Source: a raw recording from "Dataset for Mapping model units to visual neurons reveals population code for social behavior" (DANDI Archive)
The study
The authors ask how lobula columnar (LC) neuron types, which carry visual signals from the optic lobe to the central brain, together encode the sight of a female and guide the male fruit fly's courtship. They combine silencing of LC types during courtship, a deep network model and calcium imaging.

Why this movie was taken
It is one of many sessions recording visual responses of five LC types (LC6, LC11, LC12, LC15, LC17); the file does not name its type. A 4-7-day-old male was head-fixed on an air-supported ball; a screen on his right showed moving spots and an animated female changing size, position and rotation. Stimulus times are not recorded. The target is an optic glomerulus (massed axon terminals of one LC type) in the right hemisphere, in single-plane two-photon imaging of GCaMP6f (brighter when calcium rises). Left: fluorescence. Right: smoothed rise above each pixel's 25th percentile in this clip. The clip is an excerpt from mid-session, 200 frames over 59.7 s (about 0.3 s each, 15 raw frames averaged), smoothed and corrected for sideways motion only. Depth motion and bleaching are uncorrected; speckle is photon noise. No scale; orientation may be rotated or mirrored. Not chosen for content; may be uneventful.

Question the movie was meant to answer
Does calcium in these axon terminals change during the visual session, and if so when and where?

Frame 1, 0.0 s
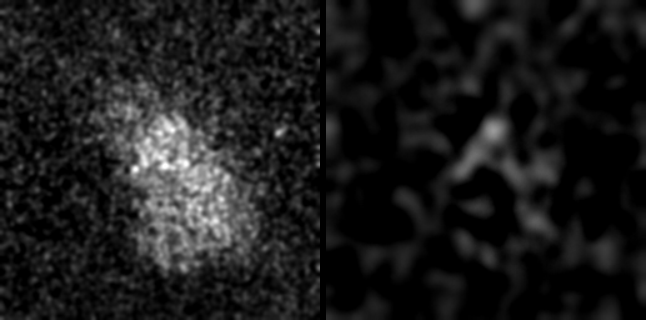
The axon terminals of one LC neuron type are packed together here in an optic glomerulus, and they look close to their resting calcium level. Each LC cell spreads its dendrites over a small patch of the lobula, where it samples part of the visual field, and sends an axon to this shared glomerulus. From other work, dozens of such cells converge here, their spatial map is largely lost in many types, and their terminals pass visual features such as small moving objects to central-brain neurons. Spikes or graded depolarization arriving at the terminals open voltage-gated calcium channels. The calcium triggers transmitter release and brightens GCaMP6f, so the signal reports presynaptic drive. The right-side screen lies on the same side as these neurons, so spots or the virtual female could excite them.

The sensor's baseline fluorescence outlines an elongated neuropil with a compact, brighter lobe joined to a broader one and a dimmer extension beyond the compact lobe, which may be differences in terminal density or in how the plane cuts the glomerulus. The rise map shows only weak, broken patches, strongest in the compact lobe and barely above those outside the neuropil. They could be slight local activity or photon noise; no glomerulus-wide response is evident.

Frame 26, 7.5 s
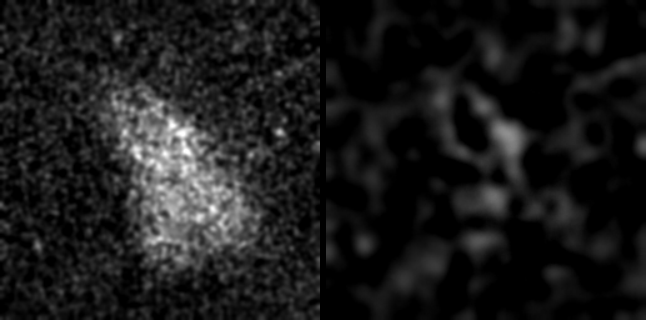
The LC terminals stay near resting calcium through these 7.5 s, with no sustained or glomerulus-wide rise of their own. From 0.6 s the rise map lifts across nearly the whole field, with a brief lull near 1.5-1.8 s, and it settles again by about 5 s. The surroundings brighten at least as much as the neuropil, so this is added background rather than presynaptic calcium entry. Screen light reaching the detector is one possible source, perhaps marking a stimulus change. Patches in the broad lobe at about 2.4-3.6 s ride on this background. Those along one edge of the compact lobe at 7.5 s appear once it has gone, but weak patches rearrange between samples and photon noise explains them as well as brief activity in a few axons would. The earlier patch in the compact lobe did not persist either, which weakens the case that it was local activity.

If many LC cells were driven together, their terminals should brighten above the surroundings across much of the glomerulus, as their axons intermingle here. Either no effective stimulus was on the screen, or the drive was too weak or brief to detect.

The dim extension now blends into the compact lobe, so their earlier contrast was not a fixed difference in terminal density; slight depth motion or noise could account for it.

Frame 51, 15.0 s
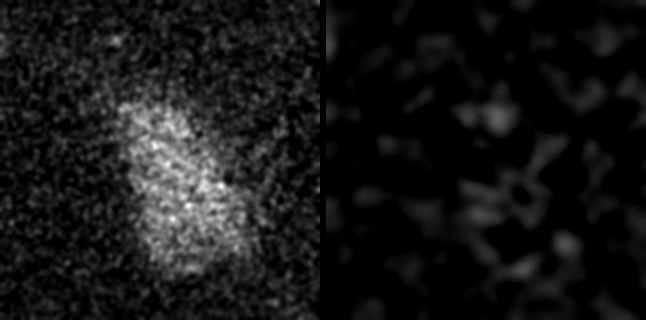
The LC terminals remain near their low calcium level through 15.0 s, with no shared rise across the glomerulus. The strongest candidate for local activity is at 8.1 s, when a compact patch in the broad lobe rises well above the surroundings while the compact lobe changes little. By 8.4 s it is gone and the glomerulus as a whole is slightly dimmer than before. A brief burst in one or a few axons could look like this, because small GCaMP6f signals can fade within a few tenths of a second, but a single sample could also reflect photon noise or a small shift in depth. Fainter compact spots at 12.6 and 13.8 s are no stronger than ordinary flicker and lie elsewhere, so I would not call them responses.

The quiet map argues against strong, sustained drive to many LC cells, but it cannot exclude steady tonic calcium, which would be absorbed into each pixel's baseline.

A small bright process beside the glomerulus flickers throughout, being brightest at about 13.2 s and hard to see by 15.0 s. It may be a neurite slipping through the focal plane; its fading need not mean falling calcium.

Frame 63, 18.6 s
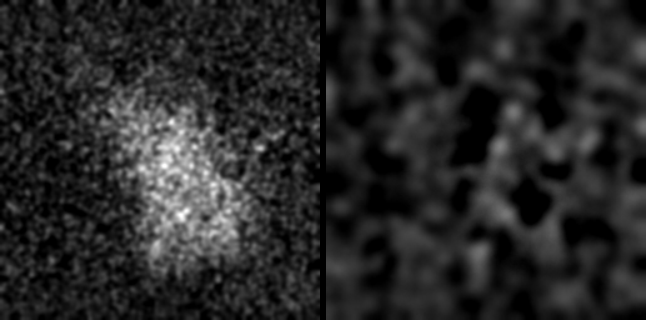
The LC terminals still show no calcium response of their own, although the rise map begins to lift at 18.0 s and is hazy across nearly the whole field by 18.6 s. The haze is about as strong outside the glomerulus as within it, and patches of neuropil stay dark. Stronger presynaptic drive should brighten mainly the GCaMP-rich terminals, so this looks like added background. Light from the screen leaking into the detector is one possible source, perhaps marking a stimulus change, but that is a guess.

The best local candidate is a streak in the broad lobe at 16.8 s, possibly brief calcium entry in a few axons. The patches at 17.4 and 18.0 s lie in shifted positions, so noise remains as likely.

Small bright spots flanking the glomerulus come and go between samples, probably neurites crossing the focal plane as the brain moves in depth, which would also complicate reading faint local changes.

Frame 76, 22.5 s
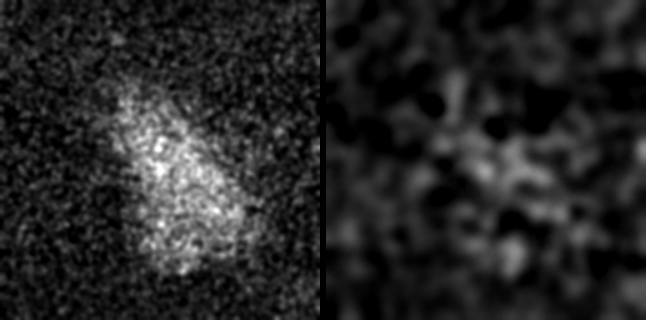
The LC terminals may be showing their first weak, distributed calcium rise, but it is too small and intermittent to call a response. The field-wide background that came on at about 18 s thins only slightly and remains raised, so activity has to be judged as what the glomerulus gains over its surroundings. By that measure the terminals are flat at 20.4 s, then rise about 8% at 21.3 s, with patches spanning both lobes. They weaken and rearrange at 21.9 s, return to their usual level at 22.2 s, and rise again by a similar but slightly smaller amount at 22.5 s across the junction between the lobes and in the broad lobe. This bias toward the neuropil fits brief presynaptic calcium entry in scattered axons. Each peak, however, is only two to three times the usual sample-to-sample variation, and photon noise grows with baseline fluorescence, so brighter neuropil should flicker more.

A short, thin streak in the compact lobe at 21.3 s could be one axon branch loading with calcium. It is gone by 21.9 s, so a shift in depth or noise remains possible.

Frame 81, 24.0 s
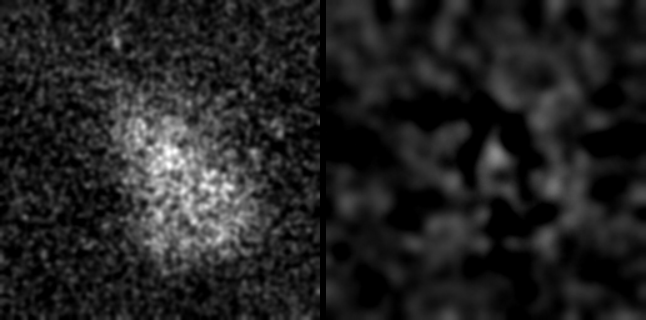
The LC terminals may have carried a small calcium rise, but it fades without growing into a glomerulus-wide response. Averaged over the glomerulus it is already highest at 22.5 s, slightly lower at 22.8 s and close to baseline by 23.1 s. Patches cluster at the junction between the two lobes at 22.5 and 22.8 s, form a more continuous area there at 23.1 s, shrink to one spot at 23.4 s, and are scattered by 23.7 s. A decline over about half a second would suit a brief burst in a few axons followed by calcium clearance and GCaMP6f decay. Still, the patches change shape each time and this is the brightest neuropil, where photon noise is largest, so the case remains weak.

A compact spot at the junction at 24.0 s appears in both fluorescence and the rise map. Because the map is computed from that fluorescence, the match is not independent confirmation, and the glomerulus as a whole is slightly below its usual level at that moment. Strong, shared presynaptic drive is still absent.

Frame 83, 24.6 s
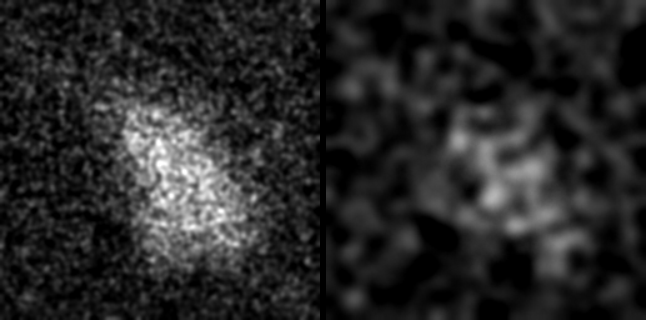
The LC terminals now show the most widespread candidate calcium rise so far, probably modest presynaptic drive shared by several axons. At 24.3 s the patches are faint and scattered over both lobes; by 24.6 s they are stronger and largely joined, running from the compact lobe through the junction into the adjoining broad lobe, and exceed most of the surroundings. Photon noise in bright neuropil should produce dips as readily as rises, so the mostly upward change, with few dark gaps, favours calcium entry more than earlier flicker did. Because LC axons intermingle here, even a small group of active cells could brighten such a spread.

The far part of the broad lobe rises little. That could reflect which axons are active, but a small depth shift bringing denser terminals into focus would also lift only part of the glomerulus. With only one strong sample, this remains provisional. The compact spot at 24.0 s did not hold its place at 24.3 s, making noise its likelier explanation.

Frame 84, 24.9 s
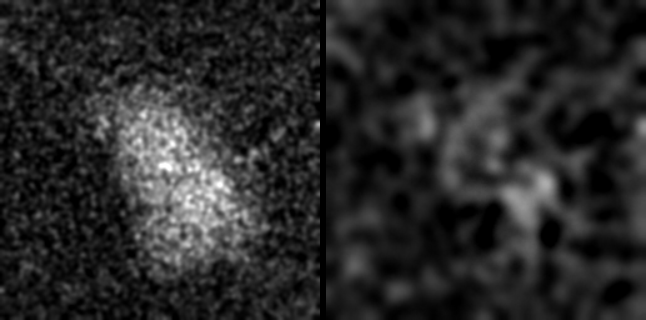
The LC terminals do not sustain the broad rise of 24.6 s. Averaged over the glomerulus and compared with its surroundings, the rise falls from about 11% to about 6% within 0.3 s. It also becomes uneven by 24.9 s: the clearest elevation is in the part of the broad lobe next to the junction, a weaker haze remains over the compact lobe, and the far part of the broad lobe shows almost none. A brief burst in several axons could do this, since a small GCaMP6f signal can halve in about 0.3 s as terminals clear calcium, leaving the most strongly driven branches bright. The fall of the whole glomerulus over neighbouring samples is harder to obtain from photon noise alone, although the remaining patches overlap the earlier ones only roughly and their exact positions should not be trusted. The rise remains a candidate for weak shared drive rather than an established response.

A small process flanking the compact lobe brightens in both fluorescence and the rise map, about as much as much of the neuropil does. It may be a neurite moving into focus, so a depth shift remains a competing explanation.

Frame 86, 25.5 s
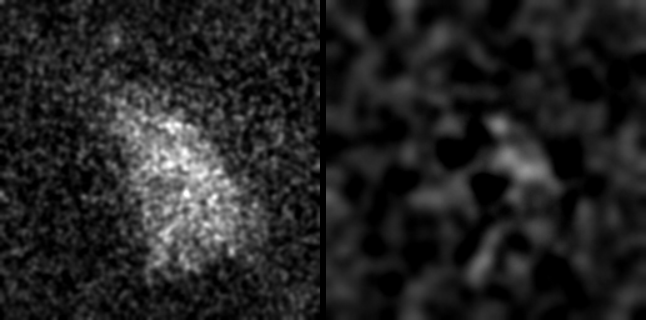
The LC terminals do not build on the possible burst at 24.6 s. By 25.2 s the glomerulus is back near its usual level above the surroundings and the elevation has broken into small patches, several no stronger than those outside the neuropil. The whole rise has therefore come and gone within about 0.6 s, as a small calcium transient would once drive ended. At 25.5 s a patch appears along one flank of the glomerulus, from the compact lobe to the junction, while the opposite flank of the compact lobe shows dark gaps. The edges of the neuropil stay within their usual sample-to-sample jitter, so this pairing is not evidence of a shift or tilt of the brain; photon noise or a few active axons could produce it without movement.

The small process beside the compact lobe has faded by 25.2 s, as a neurite leaving the focal plane would. Some depth motion at 24.6-24.9 s therefore cannot be excluded, and neither can a brief burst in a modest number of axons.

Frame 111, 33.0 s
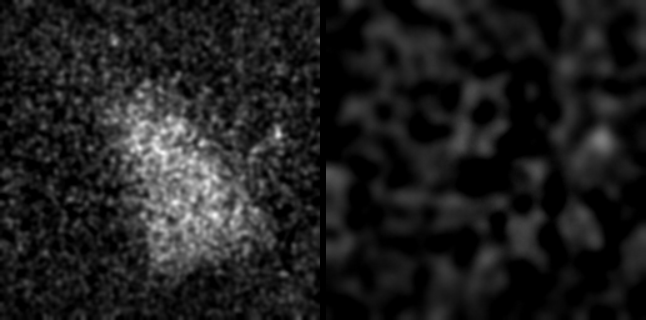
The LC terminals stay near resting calcium from 25.5 to 33.0 s, and the rise map gives no sign of shared presynaptic drive. The flank patch of 25.5 s is broken up by 26.7 s. Later patches, such as the short chain at 27.9 s and the cluster at 30.6 s, do not hold their positions, and by 33.0 s the junction is largely dark. Sustained drive to many LC axons should have persisted across these samples, but bursts under a second could fall between them.

The clearest feature is now outside the main neuropil. A thin process flanking the glomerulus shows as a spot at 29.4 s and a short strand at 30.6 s, nearly vanishes at 31.8 s, and returns at 33.0 s as the strongest local rise. Its recurrence in one place argues for a real neurite rather than photon noise. Its changing shape suggests that it drifts through the focal plane, although calcium entry into it remains possible; its cell type is unknown.

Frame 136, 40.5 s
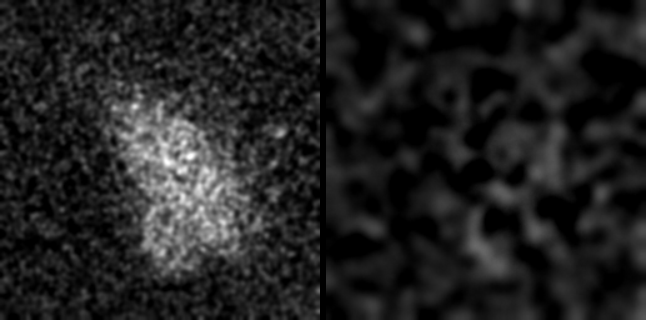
The LC terminals remain near resting calcium through 40.5 s, with no sustained or shared presynaptic drive. The best candidates are a short band across the compact lobe with a separate spot in the broad lobe at 36.6 s, then a looser network from the compact lobe into the broad lobe at 38.1 s. The elevation is arranged differently at 38.1 s, again at 39.3 s, and is weak by 40.5 s. Brief bursts in different axons could do this, but independent photon noise in bright neuropil explains it as well, and these samples are too far apart to follow a GCaMP6f decay.

Beside the glomerulus, the thin strand of 33.0 s is gone by 34.2 s, while a compact spot near its tip stays bright, then fades and reappears at 38.1 and 40.5 s. This supports a real neurite cut at varying depths, probably through brain motion. Its rise at 33.0 s therefore need not have been calcium entry.

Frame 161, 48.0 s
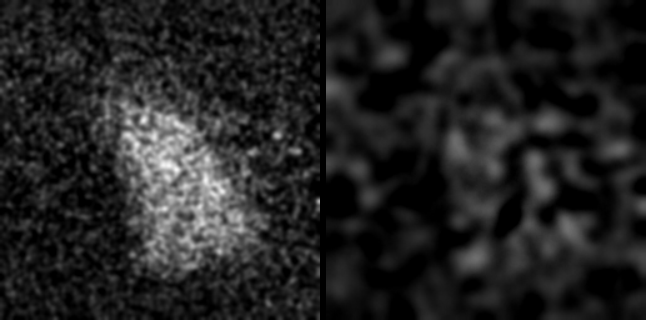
The LC terminals still show no sustained or strongly shared calcium rise through 48.0 s. The best candidate comes first, at 40.8 s, when the glomerulus gains about 8% over its surroundings. The gain is centred on the broad lobe, part of which brightens by almost a fifth, with a weaker extension toward the compact lobe. It is much reduced by 41.1 s and gone by about 41.7 s, as a brief burst in a modest group of axons followed by calcium clearance would be, though the peak is only about three times the usual variation and could include depth motion. A compact wedge in the compact lobe at 42.9 s is weaker and lasts a single sample, so noise explains it as well. Small rises at 45.0-45.3 and 45.9 s, the last a faint haze over the compact lobe and junction, are of the same uncertain kind.

The patches in the broad lobe at 46.8 s are probably less trustworthy as calcium entry. The thin strand beside the glomerulus reappears at that moment and a spot farther out gives the strongest rise, which suggests that neurites were drifting through the focal plane, although the outline of the broad lobe does not measurably change.

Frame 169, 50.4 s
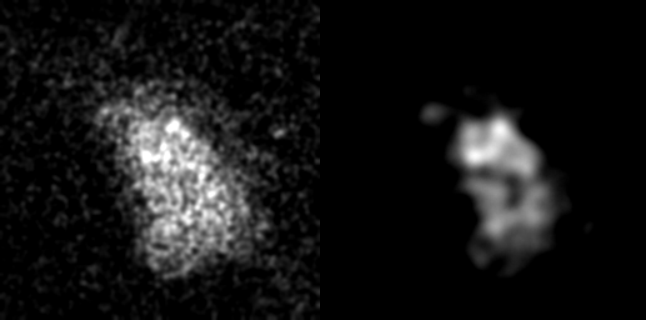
The LC terminals now show the first convincing calcium rise in this clip, consistent with many axons being driven together. The glomerulus is still patchy at 49.5 s. By 50.1 s both lobes have risen, by about 15% over the surroundings, and by 50.4 s the gain is about a third and nearly continuous. Presynaptic calcium entry through voltage-gated channels, outpacing clearance, would build GCaMP6f signal this quickly. The compact lobe rises most, by about 40%, with a weaker band separating it from the broad lobe, so drive or terminal density probably differs between them.

Depth motion could add to this, but the glomerulus keeps its outline and the flanking spot stays visible, so motion alone is a poor explanation. The surroundings begin to darken at 49.8 s, one sample before the terminals rise, and fall steeply to 50.4 s, so added background cannot explain the rise and the map understates it. The loss is field-wide, as expected if less screen light reaches the detector. In other recordings of this dataset, LC terminals also rose during or just after similar dark periods, though not in every one, so a darkening stimulus is a plausible trigger. LC6, for example, responds strongly to dark looming and moderately to darkening without edge motion [PMC5293491].

Against this rise, the candidate at 24.6 s looks minor. The round spot in the broad lobe at 48.9 s is gone by 49.2 s and was not its start.

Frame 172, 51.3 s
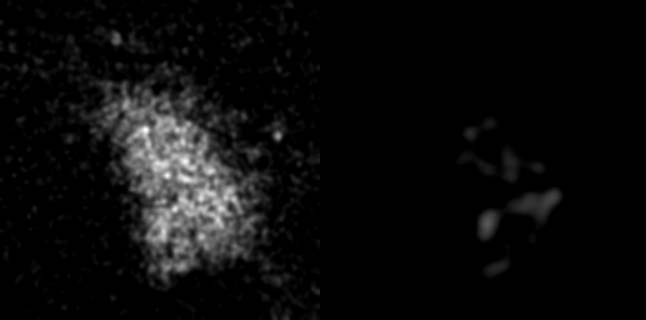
The LC terminals lose their shared calcium rise gradually, and roughly half of it is still present at 51.3 s. The rise map makes the fall look faster: it thins to two strong patches at 50.7 s, weaker pieces at 51.0 s and a faint remnant at 51.3 s. Over the same samples the whole field loses background, which reaches its lowest level at 50.7 s and stays there, and that loss lowers the glomerulus too. Measured against the surroundings, the terminals are still about 25% above their usual level at 50.7 s and about 15-20% at 51.3 s, compared with about a third at the peak. Because the surroundings reach the floor of the display, these figures are approximate.

A half-time near 1 s is slower than GCaMP6f alone need be; in hippocampal dendrites it halves in roughly 0.3 s after five spikes [PMC5138832]. The LC axons were therefore probably still receiving some drive, or clearing a large calcium load slowly, while the field stayed dark. The ordered decay, with the outline and flanking spot retained, strengthens the case for a real response over depth motion.

The leftover patches shift between samples, so they need not mark the most strongly driven axons. The decline could reflect a stimulus that had stopped changing or cells that were adapting; these frames cannot tell which.

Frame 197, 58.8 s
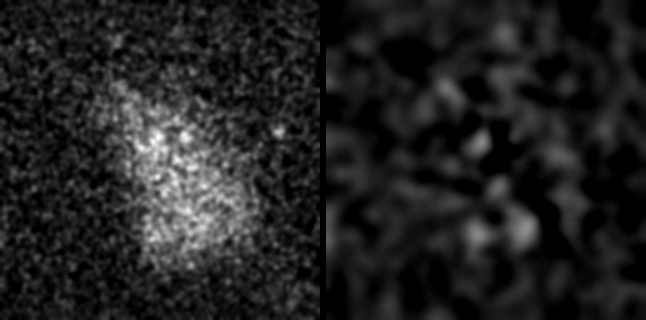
The LC terminals finish clearing their calcium by about 52.2 s and show no second shared burst through 58.8 s. The background stays low until 51.6 s and returns abruptly at 51.9 s. As it does, the glomerulus again stands out on the rise map, still about 10% above its usual level over the surroundings, so the low background had been hiding lingering calcium. By 52.2 s little of this is left, about 1.8 s after the peak, as expected once presynaptic drive ends and pumps and buffers catch up.

From 53.7 to 54.6 s the whole glomerulus is about 5-8% dimmer than usual while the surroundings are not, and it recovers by about 56 s. The flanking spot is bright at several of these moments, so a depth shift is likely, although a fall in tonic calcium cannot be excluded.

Later candidates, such as patches in both lobes at 56.4 s and compact spots at 58.8 s, have dark gaps between them and do not hold their places; noise, depth motion or activity in a few axons could produce them. The background dips again from 56.7 to 57.6 s, about a third as deeply as before, without a shared rise. This shows that modest darkening alone is not sufficient, but it does not rule out that the earlier, deeper and faster-developing change carried an effective stimulus.

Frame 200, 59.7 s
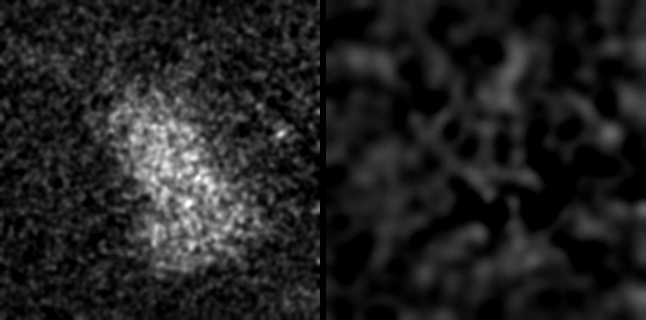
The LC terminals end the clip near resting calcium, with no second shared burst. The compact spots at 58.8 s are gone by 59.1 s. A new one in the compact lobe near the junction at 59.4 s is lost by 59.7 s, when only a thin, broken network remains, no stronger than patches outside the neuropil. Brief calcium entry in a few axons is possible, but single-sample spots that change place fit photon noise at least as well.

The flanking spot blurs and weakens at 59.1 s, then returns, probably as its neurite shifts in depth. The glomerulus shows no shared rise as this happens, so such small movements need not imitate the 50.4 s burst.

Across the minute, that burst is the only convincing response: a rise over both lobes, strongest in the compact lobe, that built within about 0.6 s and cleared over about 1.8 s. It began as the field darkened, which makes a visual trigger likely, but without stimulus times its trigger and the cell type's preference remain unknown.

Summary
Each LC neuron samples a patch of the visual field in the lobula and sends its axon to a shared glomerulus. When visual drive depolarizes the terminals, calcium enters, triggers transmitter release and brightens GCaMP6f. For most of the minute these terminals stayed near resting calcium. Rises at about 0.6-4.5 s and from about 18 s spread across the field, so they were probably added background; the second did not recede but stayed until 49.5 s. Small glomerular rises of about 6-11% at 21.3, 22.5, 24.6 and 40.8 s, with 24.6 s the largest, and a local spot in the broad lobe at 8.1 s may include brief activity in some axons, but noise or depth motion remains possible. As the surroundings darkened from 49.8 s, both lobes rose by about 15% at 50.1 s and by about a third at 50.4 s. The rise then decayed gradually: roughly half remained at 51.3 s, about 10% above baseline at 51.9 s, and little at 52.2 s. The rise map makes this decay look faster because the background stayed low until 51.6 s. No second shared burst followed through 59.7 s.

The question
Partly answered. Calcium very probably rose once, with onset at 50.1 s, peak at 50.4 s and a return close to baseline by 52.2 s. It rose across both lobes, most in the compact lobe and less in a band between the lobes. The ordered decay, the kept outline and the dimmer surroundings argue against noise, motion or added background as the main cause. The 24.6 s candidate exceeds photon noise but is unresolved between calcium and motion, and slow tonic calcium would be hidden by each pixel's baseline. With one event, no stimulus times and no named cell type, the movie cannot prove that the burst was visual or what triggered it.

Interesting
1. The compact lobe rose most at 50.4 s (about 40%), with a weaker band (about 20%) before the broad lobe (about 30%). The glomerulus may have unequally driven compartments, although noise or tilt could also produce this, and the difference had largely gone by 51.3 s. Confidence is low. Volumetric imaging with a calcium-insensitive red marker, over repeated stimuli, would test it.

2. The terminals gave one burst of about two seconds in a minute, decaying with a half-time near 1 s. The cells may be narrowly tuned, adapt, or be gated by the male's behavioural state; few effective stimuli is the simplest alternative. Confidence in the time course is moderate, because the darkened surroundings reach the display floor, and in any cause low. Repeating each stimulus while tracking ball motion would separate these.

3. The surroundings began to darken one sample before the burst, probably through less screen light, so a darkening or expanding dark stimulus might have excited the cells. Similar dark periods accompany or precede LC terminal rises in at least three other recordings of this dataset, though one such period brought none, and a shallower dip here at 56.7-57.6 s brought none. In other work LC6 prefers dark looming to darkening without edge motion [PMC5293491]. Confidence in the link is moderate, in the stimulus low. Recording screen light with a photodiode, and presenting dark looming, dark spots and full-field dimming separately, would test it.

